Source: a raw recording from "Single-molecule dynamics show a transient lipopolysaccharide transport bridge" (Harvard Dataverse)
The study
The authors label one subunit at a time (LptA, B, C, D or E) of the machine that carries LPS from the inner to the outer membrane, and film single molecules in bacteria (inferred to be live Escherichia coli) by TIRF, which lights only the side of each cell next to the coverslip. Fast recordings serve tracking; slower ones serve spot lifetimes. Other recordings use arabinose induction of LptC variants or LpxC inhibition, with controls.

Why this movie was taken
It is one of several lifetime recordings of labelled LptB, the cytoplasmic ATPase of the inner-membrane complex, in untreated cells. Grey is LptB fluorescence (tag and dye unknown); cell outlines are not shown. There is no stimulus. The 150 frames, 0.50 s apart (0 to 74.8 s), begin a 200 s recording. The view is a spot-rich 30.7 µm crop, 0.080 µm per pixel after 2x enlargement, smoothed and background-subtracted, with fixed contrast (brightest objects saturate) and no bleach or drift correction. Spots are diffraction-limited; they can also vanish by bleaching, blinking or leaving the lit zone, and some may be dye stuck to glass. Brightness and spot counts are not comparable between movies.

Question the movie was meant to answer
How long do individual LptB spots remain visible, and do they stay in place or move?

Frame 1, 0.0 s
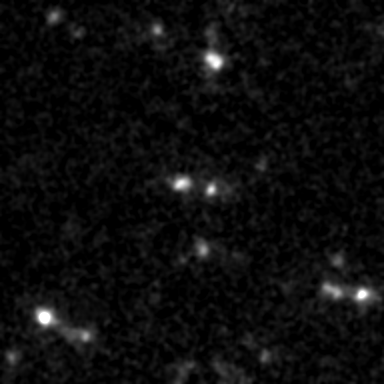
LptB is the ATPase that powers LPS export in Gram-negative bacteria. From other work, two LptB subunits sit on the cytoplasmic face of the inner membrane beneath LptF and LptG, which lift LPS out of the membrane. LptC passes it to LptA, whose periplasmic bridge leads to LptD and LptE in the outer membrane. Repeated ATP hydrolysis pushes LPS along this route. An LptB in a complete bridge should be tethered to the slow outer membrane, whereas an LptB in an unbridged inner-membrane complex should diffuse, so how long a spot stays in place can report how long a bridge lasts.

At the start, these untreated cells show a few discrete LptB spots of very different brightness. Some lie in short rows with faint haze between them, such as the bright and dim pair in the close-up, spanning about 4 µm, so each row probably belongs to one rod-shaped cell, though no outlines confirm this. The compact spots are candidates for slow LptB; the haze may be mobile LptB blurred during exposure, or cell background. The brightest or elongated spots may hold several molecules, since each complex carries two LptB, or may be dye stuck to glass. One frame cannot reveal movement or lifetime.

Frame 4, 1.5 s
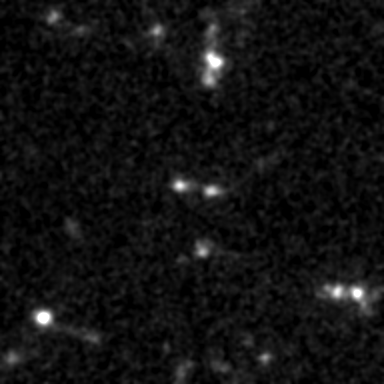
LptB already shows two kinds of behaviour within 1.5 s: some spots hold their place while others shift or blur away, as expected if only part of it is tethered. The brightest spot near the lower-left row and both spots of the central pair stay within a few tenths of a micrometre through every frame. Such confinement fits LptB in a bridged complex, but is far too brief to measure a bridge lifetime, and stuck dye would also stay still.

Other LptB is less settled. The dimmer partner of the lower-left spot spreads into a faint streak by 0.5 s, probably a molecule diffusing along the inner membrane during the exposure. In the right-hand row, the outer spot dims, then a bright spot stands about 0.4 µm inward by 1.5 s; this could be one molecule moving or one replacing another. An isolated dim spot above that row is gone by 0.5 s, through bleaching, blinking or diffusion. A new spot appears beside the bright upper one at 1.0 s and persists, perhaps a mobile LptB that slowed there.

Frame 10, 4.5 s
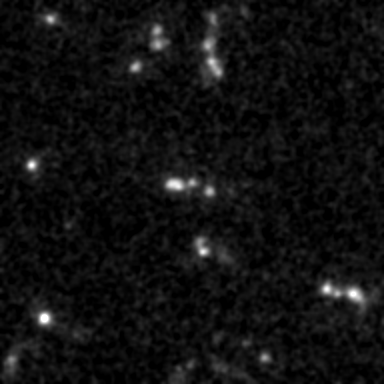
LptB keeps exchanging between confined and mobile states while some spots persist, which fits complexes that are tethered at different times rather than all at once. The lower-left spot and the right member of the central pair have now held position for 4.5 s, so they remain candidates for bridged complexes, though stuck dye is not excluded for the former. Two isolated spots appear where little was visible before, one at 2.0 s left of the bright upper spot and one at 3.0 s near the left edge, and both then stay put. Each could be a diffusing LptB that became confined, or a dye recovering from a dark state.

The bright upper spot holds until 3.5 s, then dims and resolves into weaker, adjacent spots by 4.5 s. It therefore probably held several LptB molecules, some of which bleached or moved away. In the central row, the left spot broadens and a third appears beside it, suggesting new arrivals.

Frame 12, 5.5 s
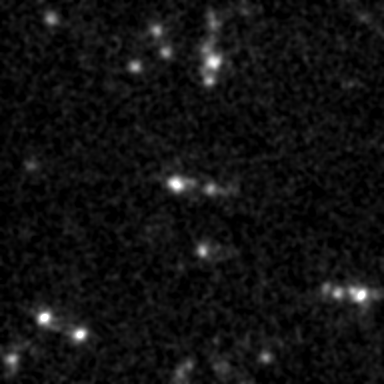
A mobile LptB was probably caught settling into a confined state in the lower-left row. At 4.5 and 5.0 s only a faint smear lay about 3 µm from the long-lived spot, and by 5.5 s a bright, compact spot stands in the same place. An LptB complex that diffuses and is then tethered, as by bridge assembly, would concentrate its light this way. A dye recovering there is the alternative, and one frame cannot show that the new spot stays put.

LptB also disappears at other sites. The spot near the left edge, first seen at 3.0 s, stayed put through 5.0 s, then left only a faint remnant in place. Bleaching or release partway through the exposure would fit its visible life of roughly 2.5 s, so this is not necessarily a bridge lifetime. Below the central row, a close pair becomes one spot. In the upper group, the lower spot shifts about 0.9 µm, by movement or replacement. The long-lived lower-left and central spots remain confined.

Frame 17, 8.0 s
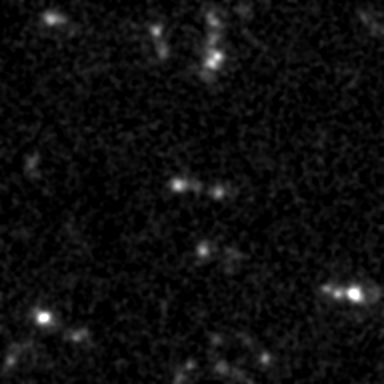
LptB's pause in the lower-left row proved brief: the compact spot of 5.5 s is a dim smear by 6.0 s, a faint streak until 7.0 s, and only a weak spot by 8.0 s. That revises my earlier reading of settling into a tether; it was more likely a transient slowing, or a bright molecule that bleached beside mobile ones. Its row-mate still holds position at 8.0 s, so stage drift cannot explain the movement.

In the central row, LptB at one site stays within about 0.2 µm but dims after 6.5 s, as if one of several molecules bleached or left. A neighbour appears about 1.6 µm away at 6.5 s, holds at 7.0 s and is gone by 7.5 s, while the far spot blurs into haze, then re-forms slightly farther out. Such short stops fit unbridged complexes or failed captures. The isolated spot left of the upper group vanishes after 6.0 s without a visible track, so bleaching, blinking and fast release all remain possible.

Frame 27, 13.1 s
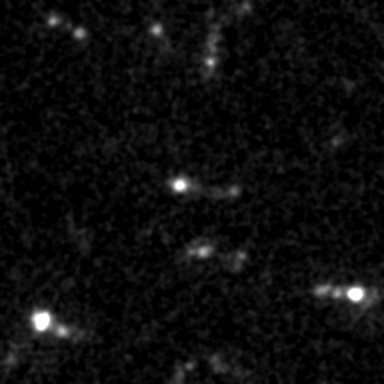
LptB is gathering at sites already occupied by confined LptB, so a site's persistence need not equal one molecule's lifetime. In the central row, a second LptB signal joins the existing spot by 10.5 s, resolves about 0.8 µm away at 11.5 s, and gives way to one compact, brighter spot by 13.1 s. The neighbour may have moved closer or left. The lower-left site also brightens by 10.5 s and stays bright, probably through a new arrival or dye recovery; a single unchanging stuck dye would not explain it. The bright upper site meanwhile dims to one weak spot, so a shared focus change is unlikely.

In the dimmer upper group beside it, LptB smeared at 8.0 s gives two compact spots by 8.5 s, about 0.9 µm apart. One keeps its place until it fades between 12.6 and 13.1 s. The brighter one blurs at 9.0 s, is compact again from 9.5 s, and drifts about 0.4 µm before fading by 12.0 s, while the spot above both stays put. These stops of roughly 2–4 s could be short tethering, but bleaching would end them just as abruptly.

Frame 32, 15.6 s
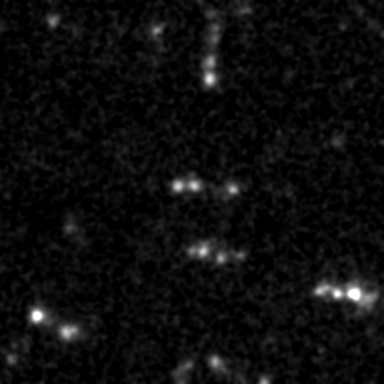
LptB is dispersing from sites where several molecules had overlapped. In the central row, the compact spot dims by 14.1 s, broadens at 14.6 s and becomes two spots about 1.3 µm apart by 15.1 s. One stays near the original position while the other lies farther along the row, supporting the earlier idea that a neighbour had moved in rather than replaced it. Such a passing encounter probably involves one confined and one mobile LptB.

The lower-left site shrinks after 13.6 s, and its centre shifts about 0.5 µm as the adjacent spot smears, then re-forms farther out by 15.1 s. Loss of one of several emitters probably explains the shift, so I should not have treated this site as a single, steadily confined LptB.

In the upper-middle group, LptB spread as a streak at 13.6 s gives way to a second compact spot that holds from 14.6 to 15.6 s, consistent with slowing. One member of the upper-left pair fades by 15.1 s without a visible track, so bleaching or release remains possible.

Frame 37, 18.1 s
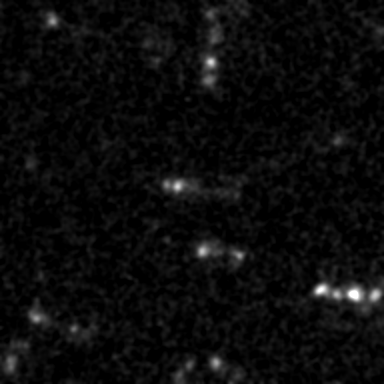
LptB is lost abruptly from two sites. The lower-left one stays bright through 17.1 s and then falls to a weak remnant at 17.6 and 18.1 s. A drop within about one frame, without a visible departing track, fits one emitter bleaching or leaving quickly. The remnant supports several labels having overlapped there, perhaps including the two LptB of one complex. In the dimmer upper group, a spot that had held its place since 0 s is also gone between 15.6 and 16.1 s without a track, so its roughly 16 s is a visible life that bleaching may have ended. Sites elsewhere brighten, which argues against a general focus loss.

In the central row, two of three LptB spots dissolve into a faint streak by 16.6 s, as mobile molecules would, while the third holds position. It elongates at 17.6 s and resolves at 18.1 s into that spot plus a neighbour about 0.8 µm outward, probably another passing LptB.

In the right-hand row, outer haze condenses into a spot by 16.1 s that stays for about 1 s, then moves about 0.4 µm farther outward by 18.1 s. That is a brief pause of mobile LptB rather than a tether. The inner end becomes compact by 17.1 s and holds so far; about 1 s cannot establish a bridge.

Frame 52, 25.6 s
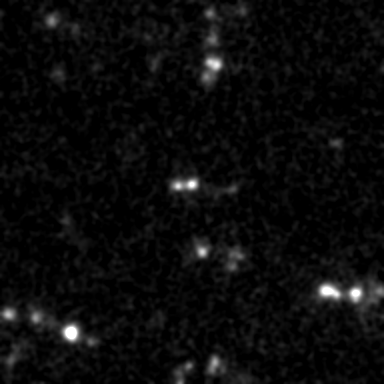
LptB reappears in a strongly confined state in the lower-left row. The weak signal of 19.1 s gives way by 20.6 s to a bright, compact spot about 0.4 µm away, which then stays within roughly 0.2 µm for 5 s. This hold outlasts the failed pause of 5.5 s, so it better fits an LptB complex tethered in a bridge, though dye recovery could explain its abrupt appearance. It brightens again by 25.6 s, so a second label may have joined it.

The confined LptB in the central row holds its place throughout while its neighbours change. The outward one is gone by 19.1 s; another stands on the opposite side at 23.1 s, and the pair then separates from about 0.7 to 1.1 µm. This supports mobile complexes passing a tethered one.

In the right-hand row, one bright LptB site also stays put, while its inner neighbour dims and a brighter spot appears about 0.5 µm along by 25.6 s, through movement or replacement.

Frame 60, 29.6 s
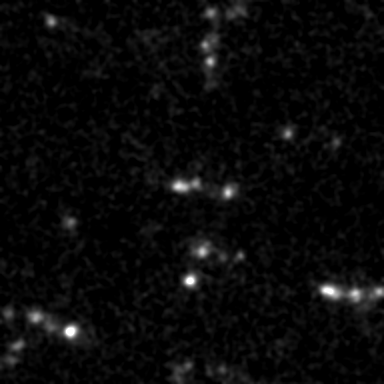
LptB in the lower-left row now gives the clearest contrast between a held and a mobile molecule. The bright spot splits at 27.1 s into two about 0.9 µm apart. The outer one is dimmer and about 1.4 µm away at 27.6 s, then gone by 28.1 s, while the other remains in place. A second label had therefore probably joined the site, then diffused off and bleached or blurred away. The remaining LptB has kept its place for 9 s since 20.6 s, which strengthens the case for a bridged complex.

In the central row, I was wrong to call the neighbour merely passing: both members stay within about 0.4 µm through 29.1 s. Haze farther out condenses into a spot by 29.1 s, as a slowing LptB would.

A spot below them, faint at 28.1 s, is bright and fixed by 29.1 s, with no visible approach. That could be capture, dye recovery or dye landing on glass. Another isolated spot, toward the left, persists from 26.1 s.

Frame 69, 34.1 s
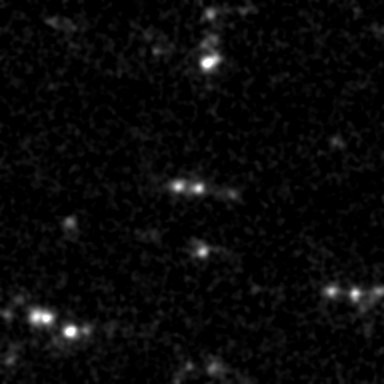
LptB signal leaves held sites in abrupt steps here, with no visible departing track. The isolated spot fixed since 29.1 s keeps an even brightness through 33.6 s and has vanished by 34.1 s. It stands about 2.6 µm from the confined LptB in the row below the central one, with no haze around it, so dye on the glass is as likely as LptB in a cell. Its roughly 5.5 s is a visible life, not a bridge lifetime. In the upper-left corner, a spot lit in one place since the start falls after 32.1 s to a weak remnant at the same position, as if one of several labels bleached or was released. The bright outer site of the right-hand row also dims at about 32.6 s but stays lit, which fits loss of part of its label.

The held LptB in the lower-left row has now kept its place for 13.5 s. A neighbour about 1.1 µm away at 32.1 s is gone by 32.6 s, again probably a mobile molecule. At the row's other end, a second spot joins by 33.1 s and brightens, an early candidate for capture.

In the central row, the partner's separation varies from about 0.9 to 1.6 µm, so I overstated its confinement; only the left member clearly holds.

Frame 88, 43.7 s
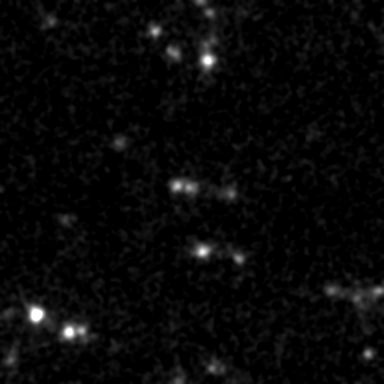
LptB in the lower-left row remains a strong tethering candidate: the inner molecule has stayed within about 0.2 µm since 20.6 s, about 23 s. A neighbour fades by 39.2 s, then another stands about 1 µm away from 39.7 to 43.7 s and keeps its place, so it may itself be held for a while rather than passing. At the row's other end, the pair dims at 35.6 s and becomes one bright spot by 39.2 s. My capture candidate was premature, since the two may have converged or one may have replaced the other.

In the right-hand row, LptB is lost from both bright sites. The outer one, held since about 6 s, falls to a faint remnant between 38.2 and 39.7 s, and the inner one fades at 43.7 s. No departing track is seen, and the lower-left spots stay bright, so bleaching or release is likelier than focus loss.

In the central row, LptB at the left site holds while its partner disappears by 40.7 s and one reappears by 43.7 s. Below it, another LptB stays fixed, as it has since 0 s, beside a shifting smear, as if tethered and mobile complexes shared a cell.

In the upper-middle group, one site dims by 35.6 s and brightens again at 40.7 s. To its left, a spot returns at 38.2 s within about 0.1 µm of one lost after 15.6 s. Dye recovery or a second molecule's arrival could explain both, so site persistence exceeds any proven single-molecule lifetime.

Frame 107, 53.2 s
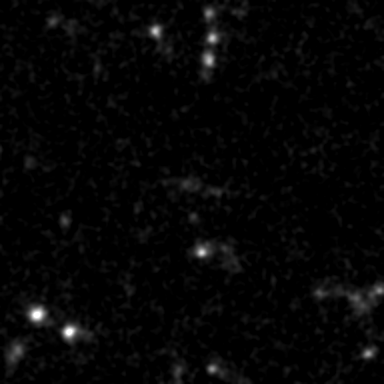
LptB at one long-held site is lost while others stay put, so confinement ends at different times in the same field. In the central row, the left site goes dark after 44.2 s, having been lit in place since 0 s. Release or bleaching could explain this, but not focus loss, since held spots elsewhere stay bright. A compact spot at 48.2 s about 1.1 µm away is haze by 50.2 s, so probably a brief stop.

The inner lower-left LptB keeps its place through 53.2 s, about 33 s since 20.6 s. A neighbour brightens about 1 µm away at 48.2 s, overlaps it at 50.2 s and has left by 51.7 s, as if a mobile LptB met a tethered complex. At the row's other end LptB also holds. The longest hold is below the central row, where signal has stayed in one place for all 53 s; it brightens and widens from about 44.7 to 52.7 s, probably because a second LptB stopped beside it.

In the upper-middle group, LptB blurs and shifts by 46.7 s, then re-forms within about 0.2 µm of its old site by 50.2 s. Recapture or a new molecule both fit, so this site's persistence combines separate stays.

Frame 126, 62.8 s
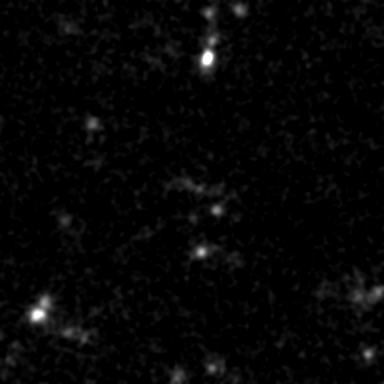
LptB is lost from one end of the lower-left row while the other end stays held. The inner site stays bright through 62.3 s, about 42 s after it lit up, and within one frame only a weak signal and a low streak remain at 62.8 s, as if the held label bleached or was released quickly. A faint neighbour about 1.6 µm away at 61.2 s had already gone by 61.7 s. The outer site persists and gains a neighbour about 1 µm away from 60.8 s. LptB below the central row also keeps its place, its signal unbroken for all 62.8 s, while its partner is compact only at 56.2 s.

In the upper-middle group, the lowest LptB site smears out by 56.2 s, is compact again near its old place by 59.7 s, then brightens to saturation by 62.8 s. Slowing LptB, joined by a second label, probably explains this, though dye recovery could contribute. The spot to its left gains a companion about 1.6 µm away from 54.2 to 59.2 s; the spot itself lasts to 61.7 s, and both are gone by 62.8 s. Their staggered losses argue against focus change.

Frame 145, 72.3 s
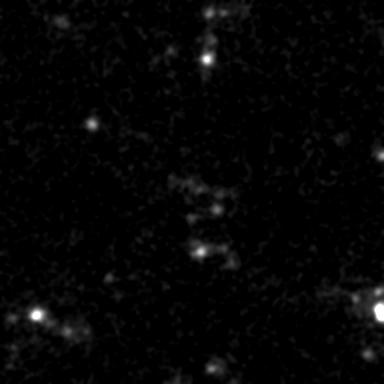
LptB's neighbours can themselves be confined, so I was too quick to treat such neighbours as mobile. Beside the outer lower-left site, the companion about 1 µm away keeps its place from 60.8 to 70.8 s, then is gone by 71.3 s without a visible track. Release or bleaching could end it. It lies across the row's axis, by about a full cell width, so it may belong to an adjoining cell or be dye on glass; two bridged complexes in one cell are not shown. At the inner site, a weak compact spot stays in place from 63.3 to 72.3 s, so the earlier loss left some label behind.

Below the central row, the fixed LptB has now held for about 72 s, the whole recording so far. Beside it, a smear condenses at sites about 1.7 µm and then 3 µm away before blurring again, probably mobile LptB pausing. Such contrast within a likely single cell argues against drift.

Just beside the right-hand row, a bright spot appears in one frame at 66.3 s and steps up into saturation by 72.3 s. That exceeds the brightness of most spots, so several labels or dye landing on glass are likelier than one tethered complex.

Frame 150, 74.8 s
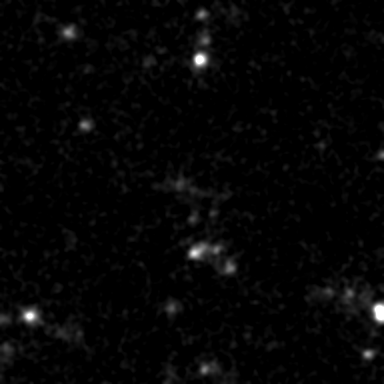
LptB at most held sites is being carried along with the cells. From 72.3 to 74.8 s the lower-left, upper-middle, isolated and below-central spots all slide about 0.6 µm in the same direction, while the saturated right-hand spot and the dim one below it do not move. Another faint spot beside the central row stays behind too. Pure stage drift would move everything, so the cells probably shifted together over the coverslip. The spots left behind are therefore probably stuck to glass, although a separately anchored cell is possible. Moving with the cells makes glass-bound dye unlikely for the outer lower-left site, and for the weak remnant at the inner one, and favours tethering within a cell envelope. It cannot tell where the bright label lost from the inner site after 62.3 s had been.

Below the central row, LptB has held its cellular position for all 75 s. By 74.8 s signal condenses again about 1.5 and 3 µm away, near the stops seen earlier, as if mobile LptB paused there. The spot above fades by 73.3 s without a track, and an upper-left smear becomes compact only at 74.8 s, too late to call capture.

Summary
LptB is the cytoplasmic ATPase that powers LPS export. From other work, its inner-membrane complex connects to the outer membrane through a periplasmic LptA bridge [PMC6744409], so bridged LptB should be nearly immobile and unbridged LptB should diffuse. A comparable case is known: the inner-membrane protein TolA slows to outer-membrane mobility when a colicin links it across the envelope [PMC5852019]. In these untreated cells, LptB was in both states from the start: some spots held while others smeared or shifted within 1.5 s. Pauses of about 2–5 s recurred. The longest hold, in the row below the central one, lasted all 75 s. The central row's left site held from 0 s to 44.2 s, the right-hand row's outer site from about 6 to 39 s, and the inner lower-left site from 20.6 to 62.3 s, leaving a weak remnant. Neighbours met held sites and left, as at 27.1–28.1 s. After 72.3 s, held spots in several cells slid together about 0.6 µm while a few other spots stayed behind. This places the sliding ones in cells and suggests the others are dye on glass.

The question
The movie answers this partly. LptB clearly shows both behaviours: compact spots hold in the central and lower-left rows and below the centre, while others become smears (5.5–8.0 s) or change position (27.1–28.1 s). Visible lifetimes range from 0.5 s or less, the most common case, to tens of seconds, and to at least 75 s at the site below the central row. That site and the outer lower-left one were still lit at 74.8 s, so their durations are incomplete. None of these is a proven bridge lifetime. Diffuse cell signal fell by about a quarter by 70 s, probably through bleaching, which shortens stays; some sites gained or lost labels, so unseen replacement lengthens them; and long losses mostly occurred within a frame or so, without a departing track to separate release from bleaching. Some isolated spots outside rows, such as the one at 28.1–33.6 s, may be glass-bound dye.

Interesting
First, LptB signal returns to the same places. A spot in the upper group was lost after 15.6 s and one lit up again at 38.2 s within about 0.1 µm; the upper-middle site also re-formed within about 0.2 µm after going dark at 45.7 s. LptD-rich regions could capture complexes repeatedly, since outer-membrane proteins cluster in slow islands [PMC5852019], but recovery of the same dye fits equally well. Confidence in the return is high, in capture low; two-colour imaging with LptD and comparison with randomised positions would test it.

Second, mobile LptB repeatedly meets held LptB, overlapping it at 50.2 s. Complexes could associate briefly, but chance overlap in a narrow cell is as plausible. Confidence in the overlaps is moderate, in association low. Simulated diffusion and two-colour LptB labelling would separate these.

Third, stops of 2–5 s occur alongside holds of tens of seconds. The short ones could be incomplete or failed bridges. Confidence is low, because bleaching also shortens stays. Varying illumination and frame interval, then depleting LptA, would show whether two bound states exist.

